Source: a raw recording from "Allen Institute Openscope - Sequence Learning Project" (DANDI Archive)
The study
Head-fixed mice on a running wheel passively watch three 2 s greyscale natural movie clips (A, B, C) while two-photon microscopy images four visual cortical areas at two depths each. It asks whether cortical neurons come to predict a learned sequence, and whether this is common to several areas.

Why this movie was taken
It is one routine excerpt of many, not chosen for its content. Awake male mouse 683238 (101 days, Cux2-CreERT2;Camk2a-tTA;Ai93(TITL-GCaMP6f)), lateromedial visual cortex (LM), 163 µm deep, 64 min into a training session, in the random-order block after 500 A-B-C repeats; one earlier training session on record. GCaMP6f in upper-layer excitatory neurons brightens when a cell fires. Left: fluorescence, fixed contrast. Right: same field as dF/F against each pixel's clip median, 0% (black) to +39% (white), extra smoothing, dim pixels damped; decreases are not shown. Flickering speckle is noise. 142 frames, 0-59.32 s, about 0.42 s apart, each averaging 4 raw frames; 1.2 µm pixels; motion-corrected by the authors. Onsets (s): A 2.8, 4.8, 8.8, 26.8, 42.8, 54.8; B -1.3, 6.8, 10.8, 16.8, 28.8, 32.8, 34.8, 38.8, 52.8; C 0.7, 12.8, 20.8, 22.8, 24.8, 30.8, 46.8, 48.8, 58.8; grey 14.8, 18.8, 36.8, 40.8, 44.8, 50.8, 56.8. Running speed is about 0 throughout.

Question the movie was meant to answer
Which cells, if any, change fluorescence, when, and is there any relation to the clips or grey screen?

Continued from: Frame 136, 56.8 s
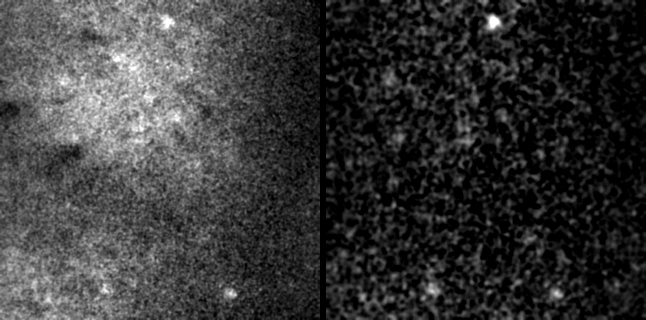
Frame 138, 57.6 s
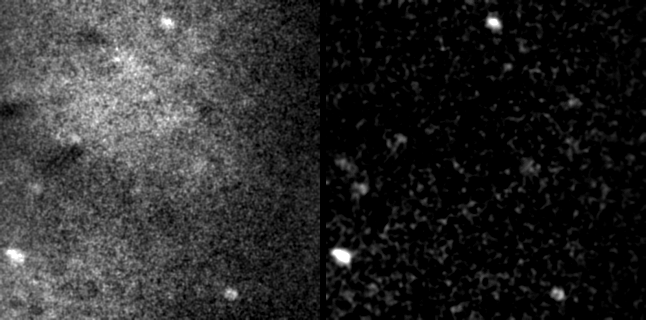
Grey recruits several neurons together, the largest candidate offset response so far. At 57.2 s, nominally 0.4 s after A gave way to grey, a lower-left-margin neuron and the soma just above the large vessel gap saturate dF/F, along with the lower-right burster, which was only modestly raised at 56.8 s. The upper-edge neuron also stays bright while the field-wide background falls, so its renewed signal probably reflects real firing.

Calcium then falls at different rates. By 57.6 s the vessel-side soma has only a faint remnant and the burster is much weaker, suggesting brief firing, whereas the margin neuron remains saturated, so it probably fired more or longer. Weak left-side sources appear as well.

Two members have a grey history. The vessel-side soma and what is probably the same lower-left-margin neuron were also active in the first second of the greys at 44.8 and 50.8 s, more weakly, after A and after C. A general offset response may therefore drive these two. The four earlier greys show nothing comparable in either cell, and the vessel-side soma also fires during clips, so coincidence remains possible. The margin neuron lies just below the lower left-margin B neuron and is a different cell, so it says nothing against that cell's B preference.

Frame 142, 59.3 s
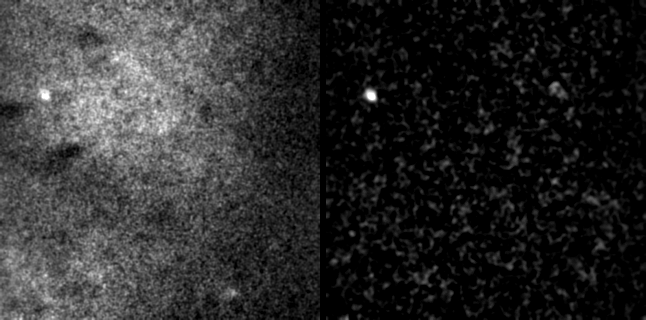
Late grey hands activity to one upper-left neuron, while the candidate offset group clears its calcium. The upper-edge neuron is nearly dark by 58.1 s. The lower-left-margin neuron fades step by step and is lost by 59.3 s, so its long signal probably reflects slow clearance after a large burst. A left-side soma peaks weakly and a lower-left-corner source flashes at 58.1 s.

The upper-left neuron saturates dF/F by 58.5 s, 1.7 s into grey and before C, then shrinks by 59.3 s, so C did not start its burst. At the same site it fired 1.4 to 1.9 s into the greys at 36.8, 44.8 and 50.8 s, so this is its fourth late-grey burst in the last five greys. A delayed offset response, or activity timed to the fixed 2 s interval, is now more plausible than coincidence. Anticipation of a clip's identity is unlikely, because different clips followed.

Half a second into C, only a faint upper-right ring is new. Overall the firing is sparse, yet much of it is tied to clip time: small sets mark early A, late A, mid-B and the end of B, each cell with a variable response and some misses.

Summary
Upper-layer LM excitatory neurons turn visual and local input into sparse spike bursts, and calcium entering with the spikes brightens GCaMP6f. A small, changing set fires at any moment. Most transients last one or two frames; larger bursts clear over a second or more. Quiet frames are not proof of silence, since one- and two-spike events are mostly missed in population imaging (PMC8060029).

Much of this firing is tied to clip time. In A, a lower-edge neuron fires at 0.0-0.5 s in the last four of six presentations, a lower-left-corner neuron from about 0.5 s in all six, a lower-right-margin neuron at about 1 s in all six, and a soma in the brighter neuropil at 0.9-1.6 s clearly in four. In B, a left-side neuron below the large vessel gap (seven of nine) and an upper left-margin neuron (eight of nine) fire mid-clip, a lower left-margin neuron at 1.1-1.9 s in about five, and a neuron just above the margin cell at 1.8-2.1 s in six. The left-side and both left-margin mid-B neurons never fired clearly during A, C or grey.

Grey is sparse but not silent: an upper-left neuron bursts late in four of the last five greys.

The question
Yes: individual cells change fluorescence, and several follow the clips. The clearest are the A neurons (3.4, 5.5, 27.8-28.2, 43.3-43.8, 56.0 s) and the mid-B neurons (0.0, 11.4-12.2, 17.7-18.5, 29.9-30.3, 33.7-34.1, 35.8, 53.9-54.3 s). With clip labels shuffled and correction for the roughly 60 sites compared, the left-side, both left-margin and the four A neurons above stay significant. Responses vary and some presentations are missed: the left-side neuron failed at 6.8 and 38.8 s. No cell follows C reliably. In grey, the upper-left neuron and two possible offset cells repeat, with fewer repeats.

The cells were picked from this same minute, so the counts may be optimistic. Locking to content in random order fits visual drive; nothing here isolates learned sequence prediction.

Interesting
1. The upper-left neuron fired at 38.7 (weakly), 46.3, 52.2 and 58.5 s, 1.4-1.9 s into greys that followed B, A, C and A and preceded B, C, B and C. It missed the grey at 40.8 s and two early greys. Slow release from inhibition, a delayed offset response or timing of the fixed 2 s interval could explain this; in primary visual cortex, layer 2/3 activity rises when an expected stimulus is omitted (PMC10849505). The site match is close; the cause is uncertain. Greys of varied length would separate a delay from the offset from anticipation of the end.

2. In the last three greys, the soma above the large vessel gap and a lower-left-margin neuron were active in the first second, before the upper-left neuron. Such an ordered offset sequence would be notable, but the vessel-side soma also fires in clips and four earlier greys lacked it. Slow changes in arousal or excitability might explain its late appearance. More greys with pupil tracking would test this.

3. The field-wide background follows the clips: up by 2-5% in mid-B, up early in C, down late in each. Image sharpness and vessel contrast do not change measurably, so focus shift is not supported. Neuropil can respond more reliably than neighbouring somata (PMC5519560), but much of the rise adds similar counts to dim and bright tissue, and a similar pattern appears in area AM of another mouse. Screen light reaching the detector is therefore a strong alternative, with neuropil adding more in bright tissue (6.7, 29.9, 52.6 s). Recording with the laser shuttered while clips play would settle it.

